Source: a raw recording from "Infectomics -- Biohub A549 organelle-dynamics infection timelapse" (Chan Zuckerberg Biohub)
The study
Live A549 human lung adenocarcinoma cells carrying a fluorescent reporter are filmed on Mantis, a combined label-free and light-sheet microscope, uninfected or infected with Zika or dengue virus (MOI 5). The collection was made to follow organelle dynamics during infection.

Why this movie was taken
It is one of 12 uninfected control fields (wells B1 and B4; this is B1), with no virus or vehicle added. Top panel: fluorescence, green = G3BP1, a cytosolic protein that gathers in stress granules. Magenta is the viral sensor channel, but this well shows only background there, so its cells appear to lack the sensor. Bottom panel: label-free phase of the same field, one plane. 0.190 µm per pixel; 22 frames, 27.8 min apart, from 5 h to 14.73 h after the other wells were infected (taking the archive's time as the first frame). Frame 2 is listed as empty and shown black. Fluorescence is a projection that may not span the cells' whole depth, shown at gamma 0.7 with fixed contrast; the brightest parts can saturate. Bleaching, drift and focus are uncorrected. Fields of one well can overlap, so they are not independent replicates. The field was not chosen for what it shows.

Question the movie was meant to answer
Without infection, how is G3BP1 distributed, and do its distribution or the cells' shape, position and number change over time?

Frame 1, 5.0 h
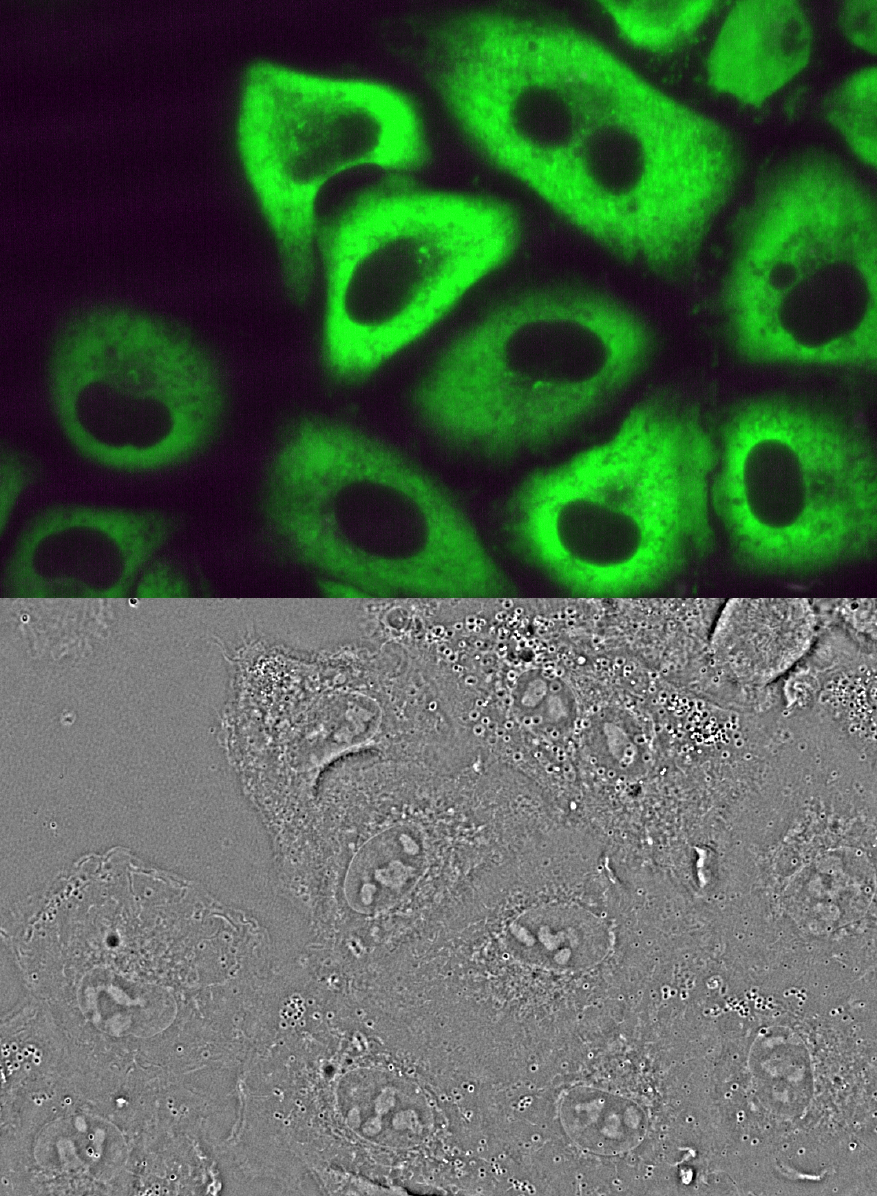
These A549 cells, a lung adenocarcinoma line with alveolar epithelial features, are in an unstressed-looking state, with G3BP1 dispersed through the cytosol. From other work, stress granule formation starts when mRNAs are released from polysomes, often after eIF2α phosphorylation, and G3BP1 promotes it by condensing with them (PMC10824102). Zika and dengue viruses can interfere with this response (PMC6613768), so this uninfected well shows what the reporter and cells do without virus.

Here G3BP1 fills the cytoplasm and is largely excluded from nuclei, whose prominent nucleoli in phase suggest active ribosome production. Small dark gaps in the signal are probably organelles that exclude cytosol. The two central cells and the upper edge cell carry a few tiny puncta beside the nucleus; these could be small G3BP1 assemblies or reporter in a perinuclear compartment, but they are too sparse to indicate a general stress response. Brightness differs between neighbours, probably through unequal expression and cell thickness.

The cells form a loose sheet bordering open substrate. The leftmost cell spreads a ruffled lamella well beyond its visible G3BP1, since so thin a sheet holds little cytosol. One large cell appears binucleate and is rich in refractile granules, probably lipid droplets or other vesicles. A compact cell at the upper right is thick, with steep borders in phase and only a small G3BP1-poor patch where a nucleus should be; it may have just left mitosis.

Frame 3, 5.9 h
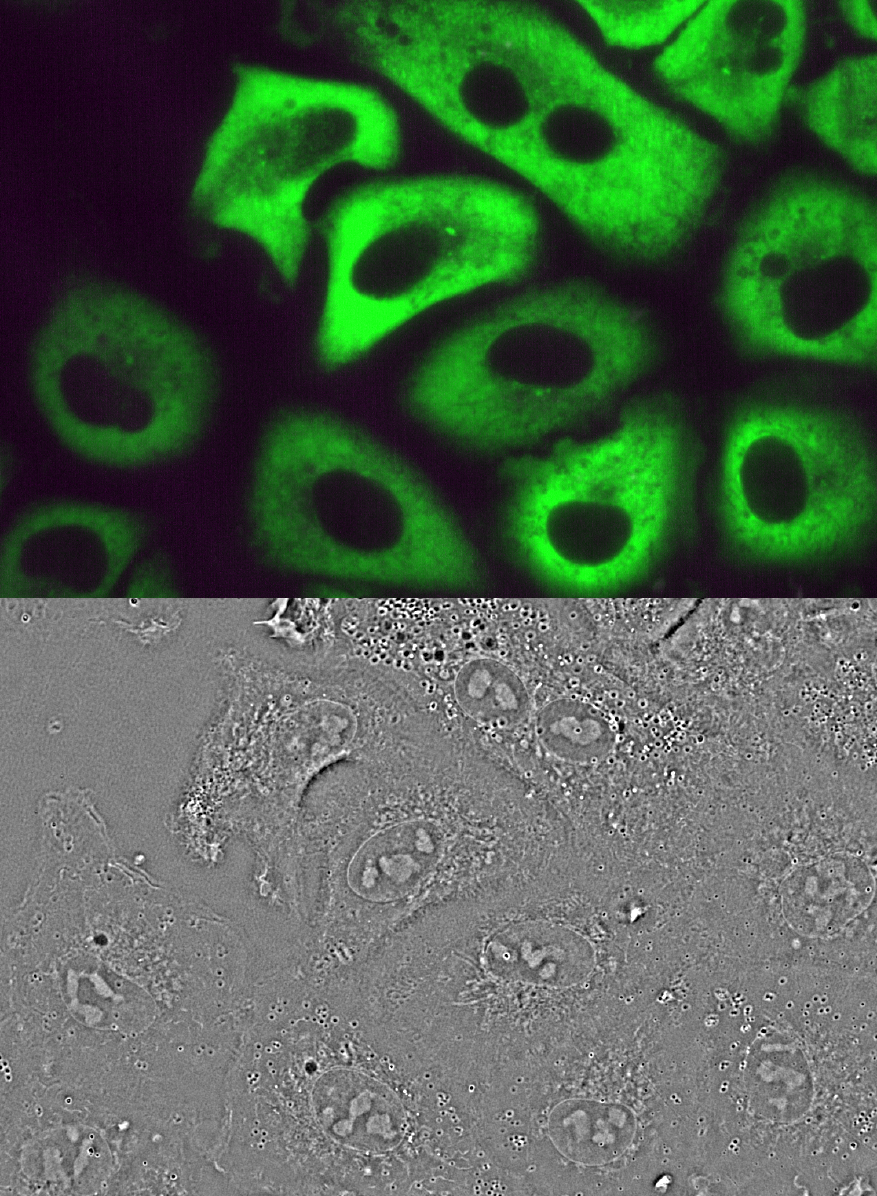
The sheet is spreading and rearranging, without any general G3BP1 condensation. The upper edge cell pushes its outer margin about 8 µm onto open substrate while its lower border becomes deeply concave between two points, probably where adhesions still hold as actomyosin pulls the edge inward. The leftmost cell extends a new ruffled protrusion into the free space. The binucleate cell's two nuclei shift together by about 9 µm toward the open side, supporting one shared cytoplasm. Cells on the right barely move, so this is unequal crawling rather than stage drift.

At the upper right, the compact cell has flattened and now shows a two-lobed nucleus that excludes G3BP1. Re-spreading together with a nucleus that is only now clearing of cytosol is what a new daughter cell does in early G1, so it has probably just left a mitosis that ended before filming; the division itself was not seen.

G3BP1 otherwise stays diffuse. The two central cells still have only sparse juxtanuclear puncta, one now brighter. Their failure to multiply over nearly an hour argues against a developing stress response, though not against small local assemblies.

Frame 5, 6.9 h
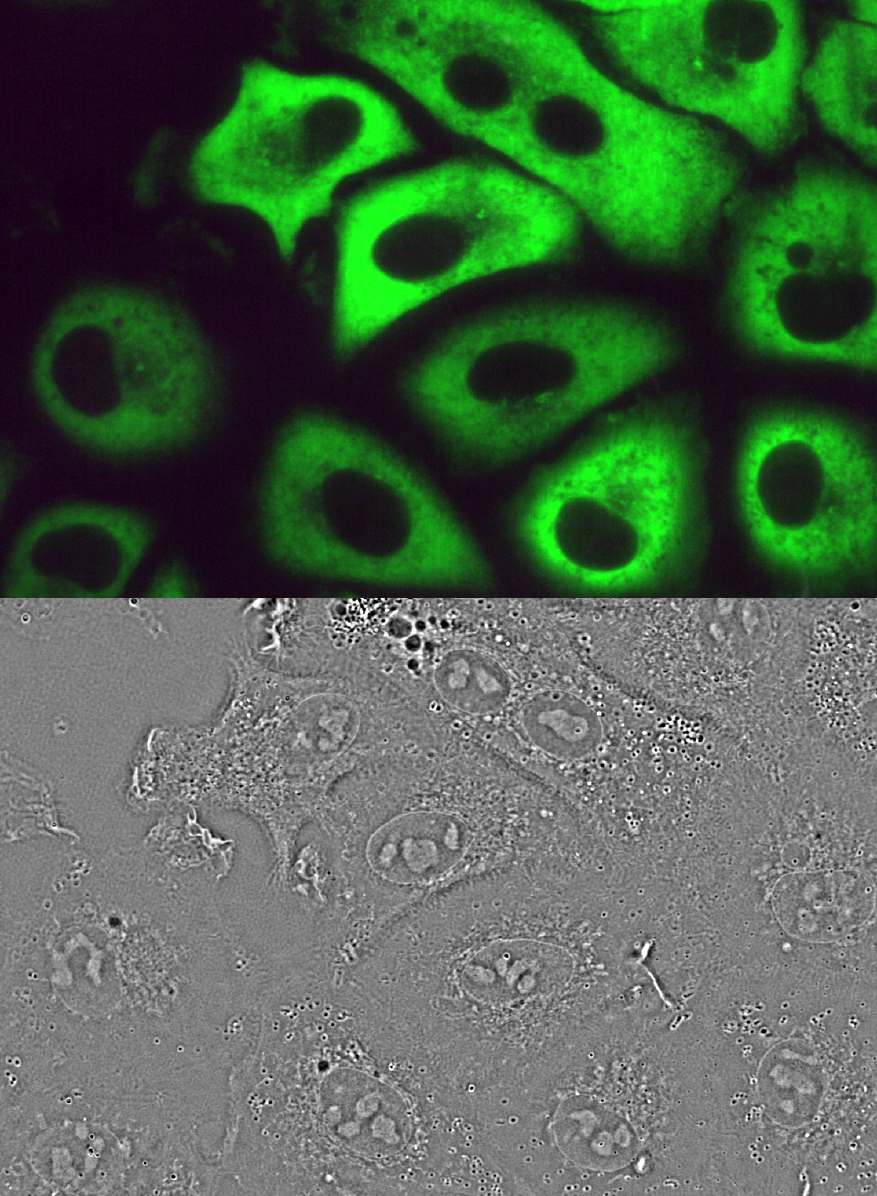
The open edge of the sheet is cycling between retraction and protrusion. The upper edge cell first drew in its outer margin by about 7 µm and narrowed, then pushed a ruffled lobe back out onto free substrate by the same distance, leaving deep concavities between its remaining attachments. This fits alternating actomyosin contraction and Arp2/3-driven actin growth, though neither is labelled. Some ruffles now carry faint G3BP1, probably because folded membrane encloses more cytosol than a flat lamella. In the leftmost cell, the nucleus has moved toward the open side, its indentation facing a granular organelle cluster, possibly the centrosomal region.

The upper right cell has spread broadly against the binucleate cell. Its nuclear profile enlarges by about a third from 5.9 h and a separate small round lobe merges into it, or passes behind it, as expected if a newly formed nucleus is importing proteins and rounding out after mitosis. In the binucleate cell, the larger round vesicles that exclude G3BP1 near its ruffled end, present since 5.9 h, now stand out in phase; they may be macropinosomes or fused vesicles.

G3BP1 remains diffuse. The bright punctum in the upper central cell has faded to weak specks, while its neighbour keeps its small juxtanuclear cluster, still no sign of a general stress response.

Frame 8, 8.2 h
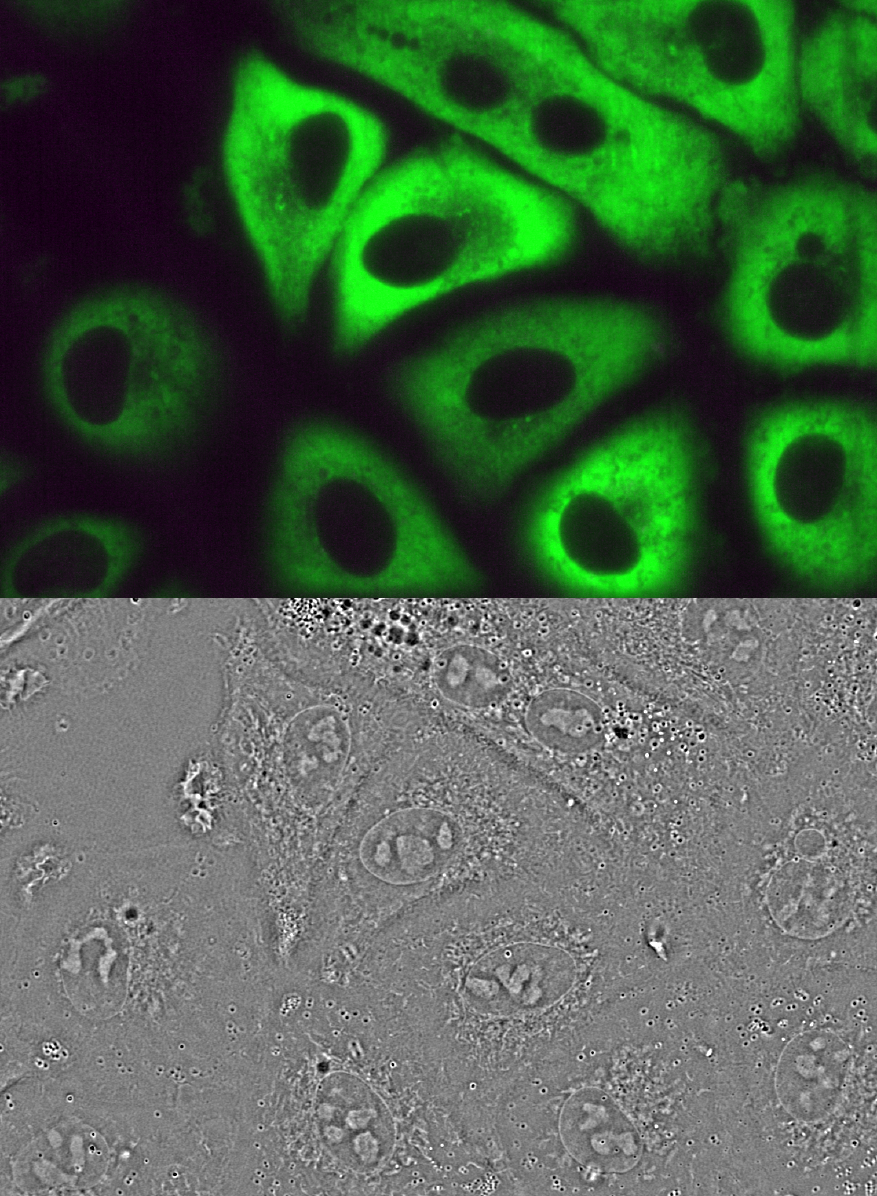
The upper edge cell has elongated along its neighbour while its outer front stalls. It withdrew the ruffled outer lobe within the first half hour, then its outer margin drew in a further 2 µm or so while its lower end crept down the flank of the upper central cell until little gap remained. Its nucleus turned with the new long axis and its outer border straightened. One protrusion probably came to dominate as Rac/Arp2/3 activity shifted there and myosin pulled in the losing side; cell contact may have favoured this. The open side is not abandoned, however: at 8.2 h a fresh ruffled patch carrying faint G3BP1 stands just beyond the outer border, probably on a thin lamella. The ruffled margin of another cell also advances into the opening from above.

In the right-hand cell, a round body about 5–6 µm wide that excludes G3BP1 has lain beside the nucleus from the start; its rim is now sharp in phase and as thin as the nuclear envelope. That favours a micronucleus, though a vacuole is not ruled out.

G3BP1 remains diffuse. Sparse juxtanuclear specks persist in the edge cell and lower central cell. They stay on the organelle-rich side of the nucleus, which fits a perinuclear compartment at least as well as stress granules.

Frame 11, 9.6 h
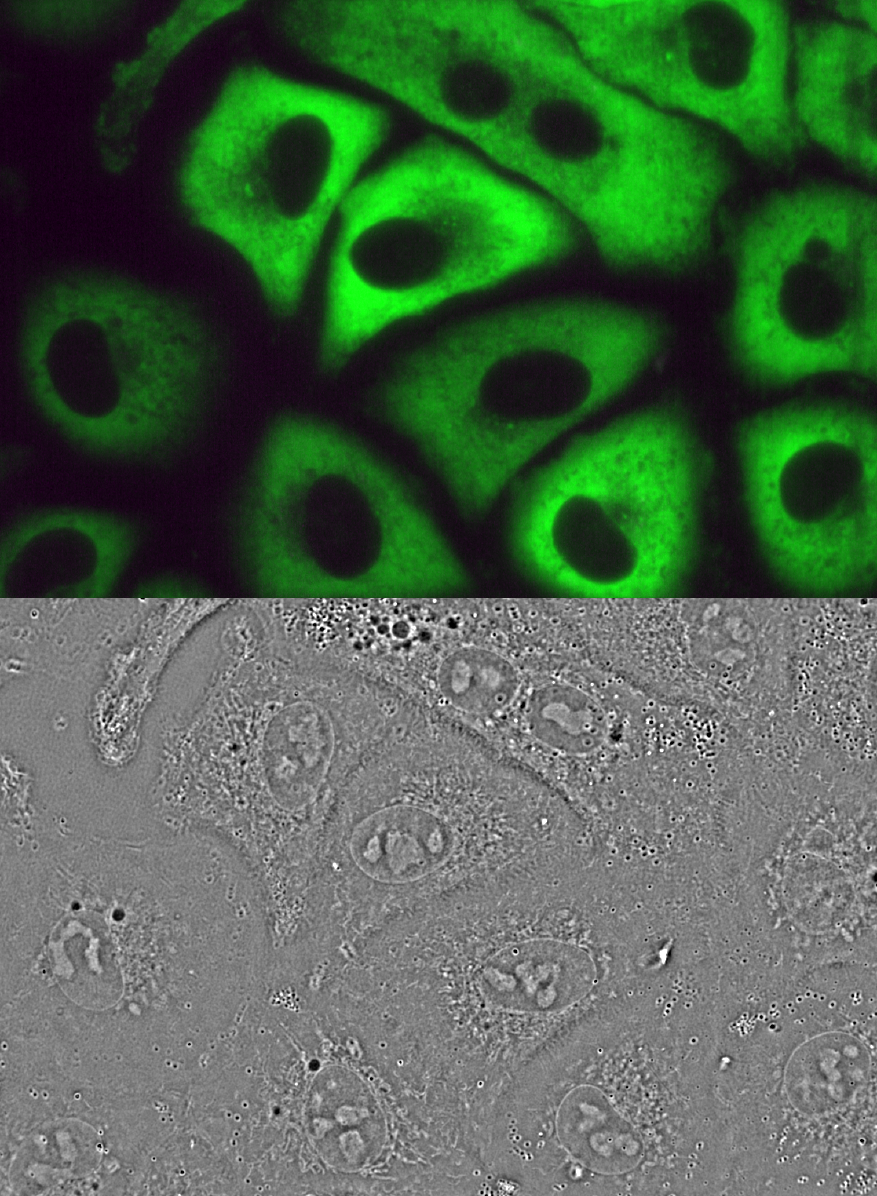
The edge cell is advancing again over open substrate. From 8.7 h its outer margin bulges forward, then broadens into a ruffled front, gaining about 7 µm in 1.4 h; the nucleus follows by about 4 µm while the narrow rear stays anchored. The G3BP1-rich body moves too, so cytoplasm is flowing in behind the lamella, probably under renewed actin assembly and weaker local contraction.

Another cell sends a thick, ruffle-tipped arm into the opening from above, carrying visible G3BP1 and therefore real cytosolic volume. In the lower right cell, the nucleus becomes indented beside its granular organelles, perhaps through cytoskeletal forces around the centrosome.

G3BP1 stays diffuse. The edge cell's specks form a short elongated cluster near 8.7 h and remain visible as a spot at 9.6 h; those of the lower central cell weaken over the same time. All lie in the G3BP1-poor, organelle-rich zone beside the nucleus, and the edge cell's move with it. That favours a perinuclear compartment, though clustered small granules could look similar.

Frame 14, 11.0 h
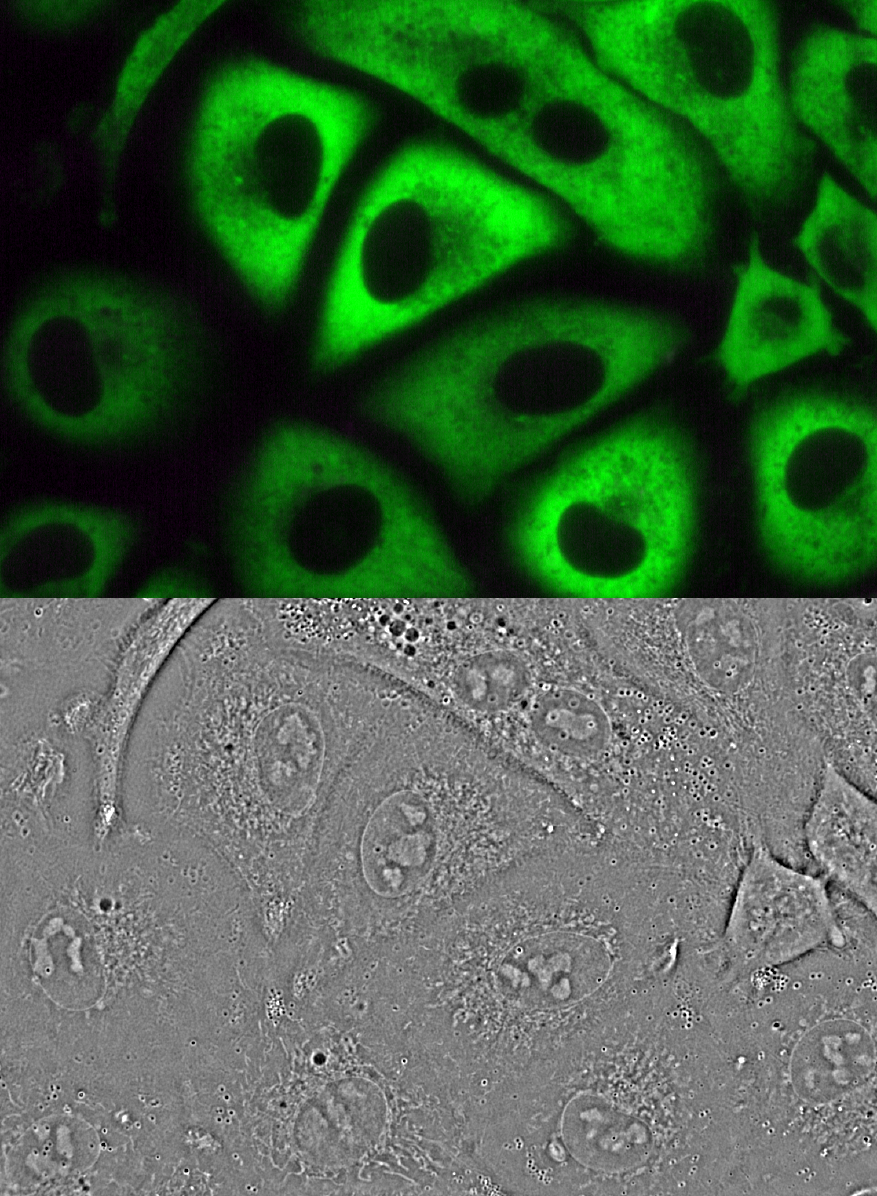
The right-hand cell has divided, giving this uninfected field a clear mitosis. By 10.1 h it has rounded up, leaving fine retraction fibres on the substrate that mark its former spread area. G3BP1 now fills most of the cell, with only a faint central patch excluded, probably condensed chromosomes, as expected once the nuclear envelope breaks down and cytosol mixes with nuclear space. It is still round at 10.6 h; by 11.0 h two angular, similarly bright daughters stand in its place, touching and beginning to spread. Cytokinesis fell between frames. G3BP1 is again lower over their nuclei, consistent with re-formed envelopes. The round body seen beside the parent nucleus can no longer be followed.

In the lower left-central cell, nucleoli have become indistinct within a streaky nucleus, possibly early prophase, though focus could contribute.

The arm in the opening has lengthened and tapered, while the upper central cell's nucleus has turned upright. G3BP1 does not condense into granules, even through division.

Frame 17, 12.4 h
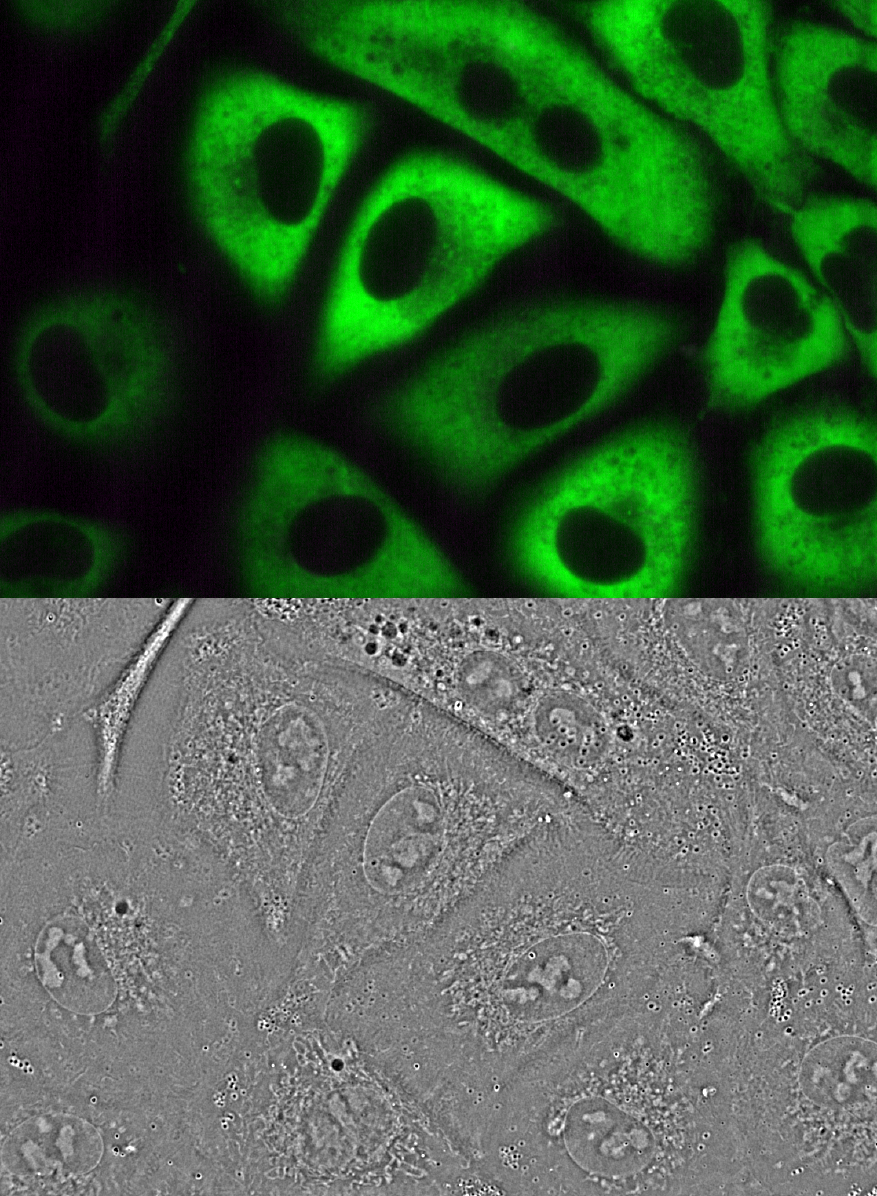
The two daughters are re-entering interphase: they flatten back onto the substrate while their nuclei rebuild. Their angular, spiky outlines become smoother and broader, probably through renewed adhesion and Arp2/3-driven spreading. Most of the change comes by 11.9 h. G3BP1 over the nuclei falls from faint to almost none as the nuclei enlarge, from about 95 to 114 µm² in one daughter between 11.5 and 12.4 h. Import through the new envelopes probably swells them with nucleoplasm that lacks G3BP1, while flattening leaves less cytosol above and below. By 12.4 h phase shows nuclear rims and nucleoli, as expected when rRNA synthesis resumes. Both nuclei are lobed, perhaps because the envelopes formed around uneven chromatin masses.

The lower left-central cell is probably close to mitosis. Its nucleoli, indistinct at 11.0 h, partly return by 11.9 h, but by 12.4 h they are lost in a coarsely grainy nucleus, while its neighbours' nucleoli stay sharp. The cell is still flat and its nucleus still excludes G3BP1, so the envelope barrier holds; this fits late G2 or prophase, when nucleoli come apart as chromosomes condense.

The arm in the opening thins and its G3BP1 recedes from the tip, so cytosol is draining back. Elsewhere cells shift little, and G3BP1 remains diffuse with only sparse specks.

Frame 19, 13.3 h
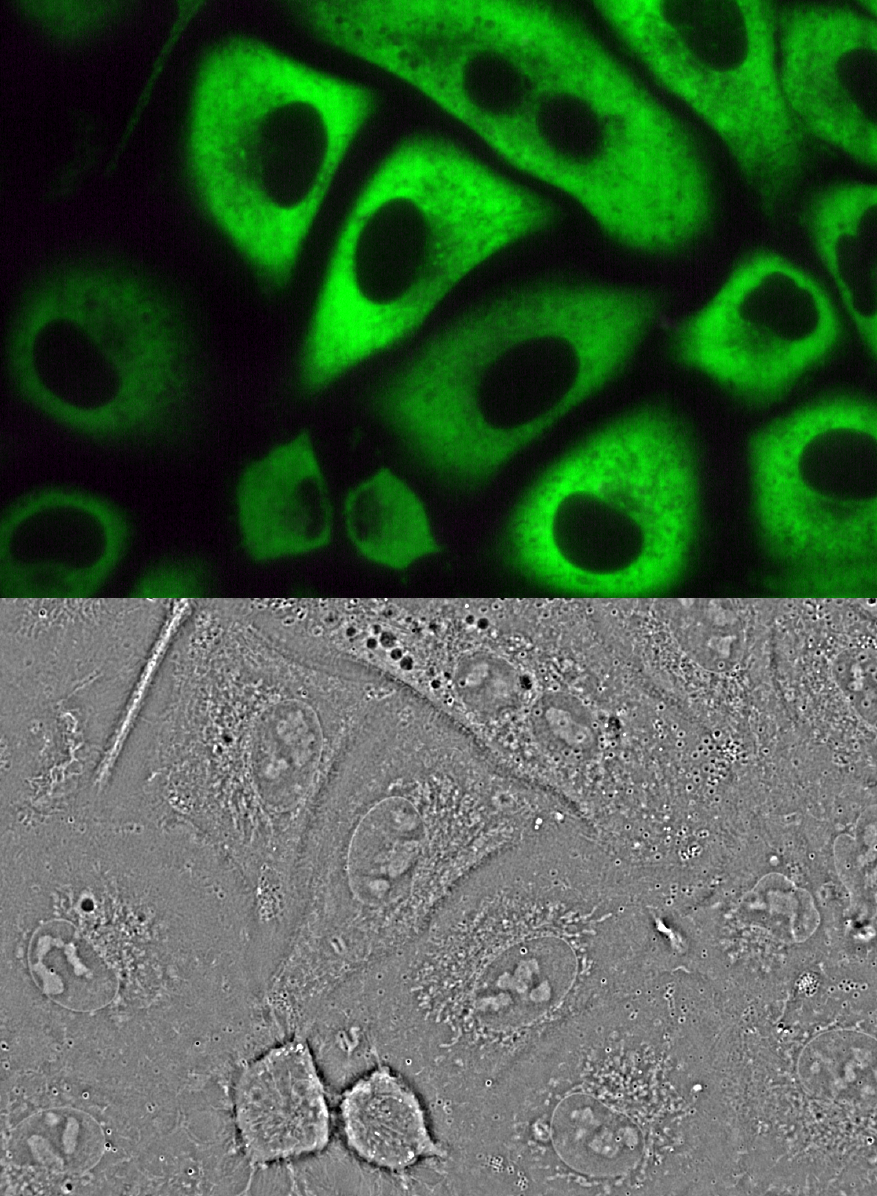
The lower left-central cell has divided, the second mitosis in this field. At 12.4 h it was flat, with G3BP1 still excluded from its nucleus; by 12.9 h it had rounded, leaving radial retraction fibres, and G3BP1 had entered the former nuclear space around a thin dark band, probably a metaphase plate seen edge-on. By 13.3 h two daughters lie on either side of that plane, still joined at a narrow junction, as expected if the spindle pulled chromosomes perpendicular to it. Envelope breakdown, metaphase and furrowing thus all fit within about an hour.

Each daughter has a G3BP1-poor patch facing its sister, probably a nucleus re-forming and lying toward the cleavage site. Angular corners suggest re-spreading has begun.

The earlier daughters are beginning to separate, their nuclei still lobed. The arm in the opening narrows further, with little G3BP1 left. Sparse juxtanuclear specks persist in the edge and upper central cells, but G3BP1 again passes through division without visible granules.

